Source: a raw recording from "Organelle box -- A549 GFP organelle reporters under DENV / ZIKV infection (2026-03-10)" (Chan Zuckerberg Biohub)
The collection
Live A549 human lung adenocarcinoma cells, each well carrying one GFP-tagged organelle marker, were imaged in 3D on a spinning-disk confocal with dengue virus, with Zika virus, or uninfected (two control wells). For this marker there are 16 dengue fields (well C5), 16 Zika fields (D5) and 29 control fields (A5, B5). Fields of one well may overlap and are not independent replicates.

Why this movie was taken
It is one dengue field from well C5, not chosen for what it shows, so it may be uneventful. Left: GFP-tagged G3BP1, a marker for stress granules, as the archive's maximum projection, which may not span the cells' whole depth (gamma 0.7, fixed contrast; the brightest parts can saturate). Right: label-free phase, one plane. 0.353 µm per pixel. Only 4 frames, at 0, 6, 12 and 18 h after the first frame; filming began a few hours after virus was added, dose not given. No channel reports which cells are infected. Cells can move, divide or detach unseen between frames. Bleaching, drift and focus are uncorrected.
Question the movie can be used to ask: in a dengue-exposed well, do the distribution and brightness of G3BP1-GFP, and the shape and number of cells, change or stay the same over 18 h, and in which cells?

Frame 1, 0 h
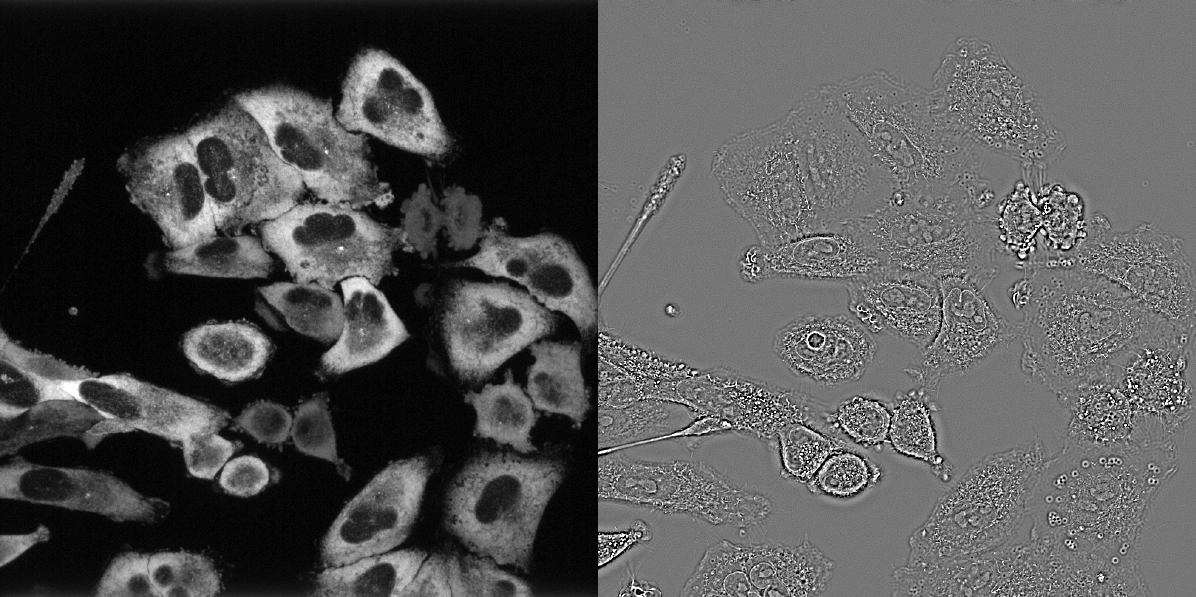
These A549 lung epithelial cells carry GFP-tagged G3BP1, an RNA-binding protein that is normally dispersed in the cytoplasm. When stress halts translation, often through eIF2α phosphorylation, untranslated mRNA is released from polysomes and G3BP1 condenses with it into stress granules. Dengue replicates its RNA on ER membranes, and the double-stranded intermediates can activate the kinase PKR. In other studies, however, flaviviruses often limit granule assembly, and dengue non-coding RNA binds G3BP1. A diffuse signal therefore would not show that a cell is uninfected.

At this point most cells look unstressed by this marker: G3BP1 fills the cytoplasm and is largely excluded from the nuclei, which stand out as dark ovals or lobes. Several cells have one or a few tiny bright puncta near the nucleus, too sparse to resemble a full granule response; they could be small granules or other condensates. Brightness differs between neighbours, probably reflecting tagged-protein level and cell thickness.

Most cells are spread and adherent, with a few compact or rounded. One symmetrical, blebbing pair, each half with a dark, parallel bar that is probably chromatin, looks like daughters finishing division, although dying cells remain possible. Nothing here identifies infected cells, so this is the baseline.

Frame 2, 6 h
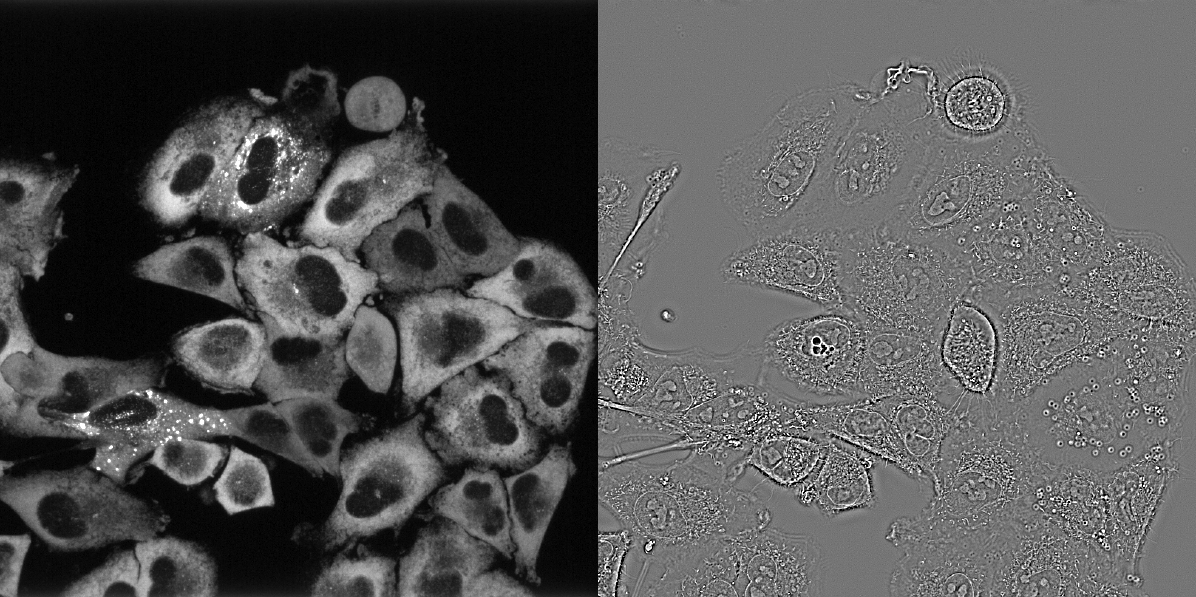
Two cells have now condensed G3BP1 into many cytoplasmic foci, a pattern that fits stress granule assembly. In the upper cell with the two-lobed nucleus, which had only tiny puncta at 0 h, the foci crowd around the nucleus; in an elongated cell at the lower left, rounder foci spread along the cytoplasm. Both remain attached, and touching neighbours keep mostly diffuse G3BP1, so the trigger seems to act within individual cells. Viral double-stranded RNA activating PKR could explain this, but so could another stress, and six-hour sampling hides when the foci formed or whether they cycle.

The rest of the population continues to grow. Two flat cells with similarly dim G3BP1 now lie near the former blebbing pair, supporting the division reading. At the upper edge, probably where the cell with the three-lobed nucleus was, a rounded cell with a narrow dark central plate looks like metaphase, its G3BP1 evenly dispersed.

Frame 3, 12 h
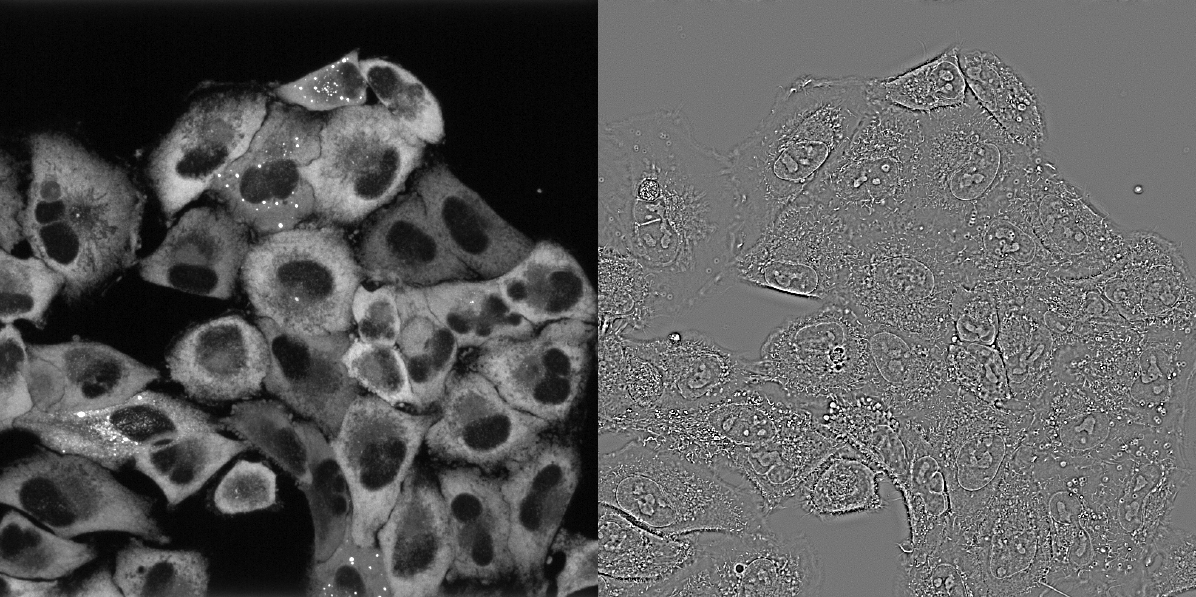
The granule response is changing rather than simply building up. In the upper cell with the two-lobed nucleus, the crowd of foci has given way to about twenty discrete, round ones, roughly 1.2 µm across, in a smooth, diffuse cytoplasm. The cytoplasm between foci is also brighter than at 6 h, so much G3BP1 has probably returned to the soluble pool; the remaining granules are no larger than the biggest at 6 h, so nothing here requires fusion. GADD34 feedback, which reverses eIF2α phosphorylation, could do this. Stress granules cycle this way in interferon-treated hepatitis C infection [PMC4996823], and a few sporadically oscillating granules have been reported in dengue-infected hepatoma cells [PMC5225315], but a single decline does not show cycling. The elongated lower cell keeps its foci, now clustered mainly on one side of the nucleus.

Two more cells show scattered foci: one at the top of the colony and one at the lower edge. The top cell and its granule-free neighbour lie where the metaphase cell was, so they may be its daughters, with only one responding. The compact cell in mid-colony, likely mitotic at 6 h, has been replaced by two small cells, consistent with division. Most cells remain attached with diffuse G3BP1, and infection status is still unknown.

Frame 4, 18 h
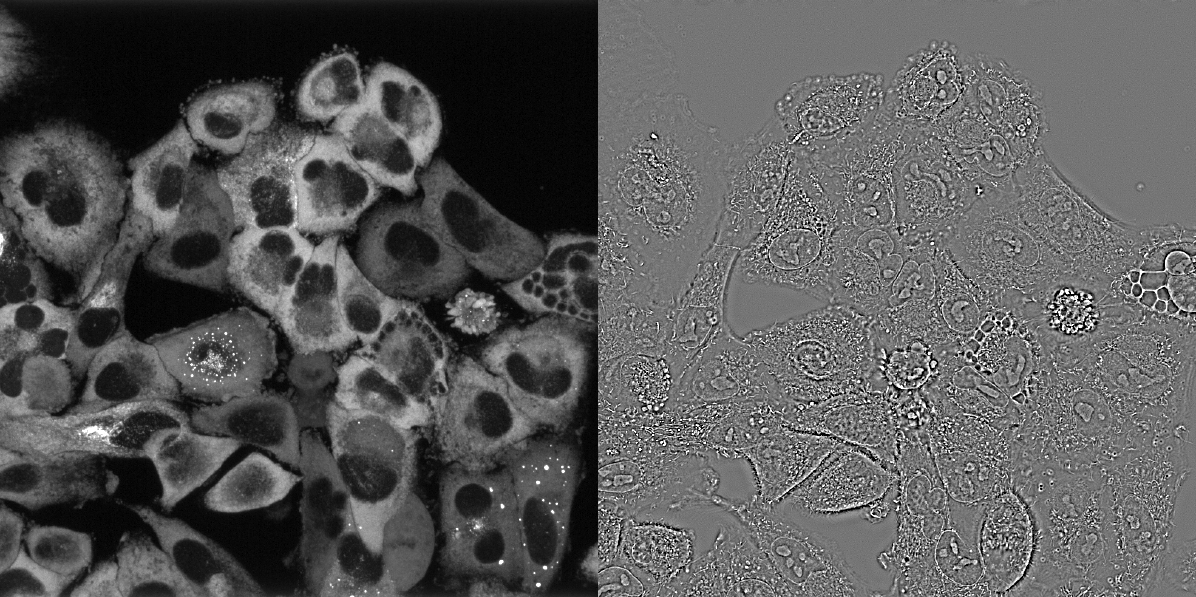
Stress granule assembly is now turning over across the colony: new cells respond, some earlier ones relax and others persist. A flat cell left of centre, probably the granule-free rounded cell of 12 h, has dozens of foci around and over its nucleus, and two neighbours at lower right now carry scattered round granules. The upper cell with the two-lobed nucleus has lost its large granules, keeping only fine speckle and puncta along one border; the top cells also lack obvious foci, though movement makes identities there uncertain. The responder at the lower edge still holds several granules. Such asynchrony fits stress and recovery decided cell by cell. PKR could drive it, yet in dengue-infected hepatoma cells PKR was activated without eIF2α phosphorylation or granules [PMC5225315], so the trigger stays open.

The elongated lower cell differs: its G3BP1 has gathered into a dense, irregular patch beside the nucleus, perhaps a persistent aggregate or protein held at remodelled membranes rather than ordinary granules.

Division continues, with a rounded cell at the lower edge showing a dark, metaphase-like plate. Damage also appears. Large vacuoles that exclude G3BP1 crowd two cells clearly, possibly swollen ER or endosomes. A rounded body with a fringe of blebs and a few bright G3BP1 puncta looks like a dying cell. A second, dimmer blebbing body has a bar-shaped dark centre like the pair at 0 h, so it could be dividing or dying. The history of these bodies is untraced, so any link between granules and damage is untested. Most cells remain attached with diffuse G3BP1.

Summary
G3BP1 is dispersed in the cytoplasm while translation runs. When stress releases mRNA from polysomes, it condenses with that RNA into stress granules, which dissolve when translation recovers. At 0 h nearly all of these A549 cells held diffuse G3BP1, with only tiny puncta in a few. By 6 h two cells had formed many foci. By 12 h the upper one kept about twenty round granules in a diffuse background, and a cell at the top and another at the lower edge had formed their own. By 18 h the upper cell had nearly cleared its granules and the lower-edge cell kept some, while a cell left of centre and two at lower right had newly assembled them. The elongated lower cell instead went from spread foci (6 h) to one-sided clusters (12 h) to a dense patch beside the nucleus (18 h). The colony meanwhile divided and spread. Two clearly vacuolated cells, one probably dying cell and one ambiguous blebbing body appeared at 18 h. Four uninfected fields showed no cell with clustered granules, so the response is probably linked to exposure to virus. PKR activation is one candidate, but dengue-infected hepatoma cells activated PKR without eIF2α phosphorylation or detectable granules [PMC5225315].

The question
Partly. G3BP1 distribution changes in a small, shifting minority: two cells at 6 h, four at 12 h, and at 18 h three clear new responders alongside the persistent lower-edge and elongated cells and the residual speckle in the upper one. Most cells stay attached with diffuse G3BP1. Tiny puncta alone mean little, since uninfected cells have them too. Clusters of granules were absent from four uninfected fields (two wells) at all four times, but rose from none at 0 h to several cells by 18 h in a second dengue field of this well. Typical G3BP1 brightness falls by about a fifth over 18 h, against 7 to 15% in the uninfected fields, so most of the decline may be bleaching or spreading. The area covered by cells grows from about 41% to 62% of the field, and cell number rises through division, with migration contributing; uninfected fields fill in too. Shape changes mainly through spreading and mitosis, then vacuolation and rounding in a few cells at 18 h. The comparison links granules to the dengue well, but dengue fields from one well and no infection label cannot show which cells are infected or that virus triggers granules in the same cell.

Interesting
1. The elongated cell's patch beside its nucleus suggests that granules can fail to resolve, or that G3BP1 gathers at viral replication membranes or an aggresome. Similar dense patches beside nuclei appear at 18 h in several cells of the second dengue field and in none of the four uninfected fields. The change is clear, its nature uncertain. Staining for dsRNA, NS3, eIF3 and vimentin would separate these.

2. The two lower-right responders at 18 h occupy the place of one large cell at 0 h and may be its daughters; the top pair, also possible sisters, differed at 12 h. Inherited virus or stress state might synchronise some sisters. Confidence is low; filming every 10 minutes with a viral reporter would establish lineage and timing.

3. Large vacuoles appear at 18 h in two cells without visible granules. The second dengue field also has vacuolated cells at 18 h, some with a bright G3BP1 patch beside the nucleus, so vacuoles and condensed G3BP1 do not exclude each other; no such cells were seen in the uninfected fields. They could be swollen ER, endosomes or macropinosomes; Zika virus can induce ER-derived vacuoles and paraptosis-like death in other cells [PMC9555206], but whether dengue does so here is a guess. ER and endosome markers, envelope staining and vacuole counts across all wells would test it.

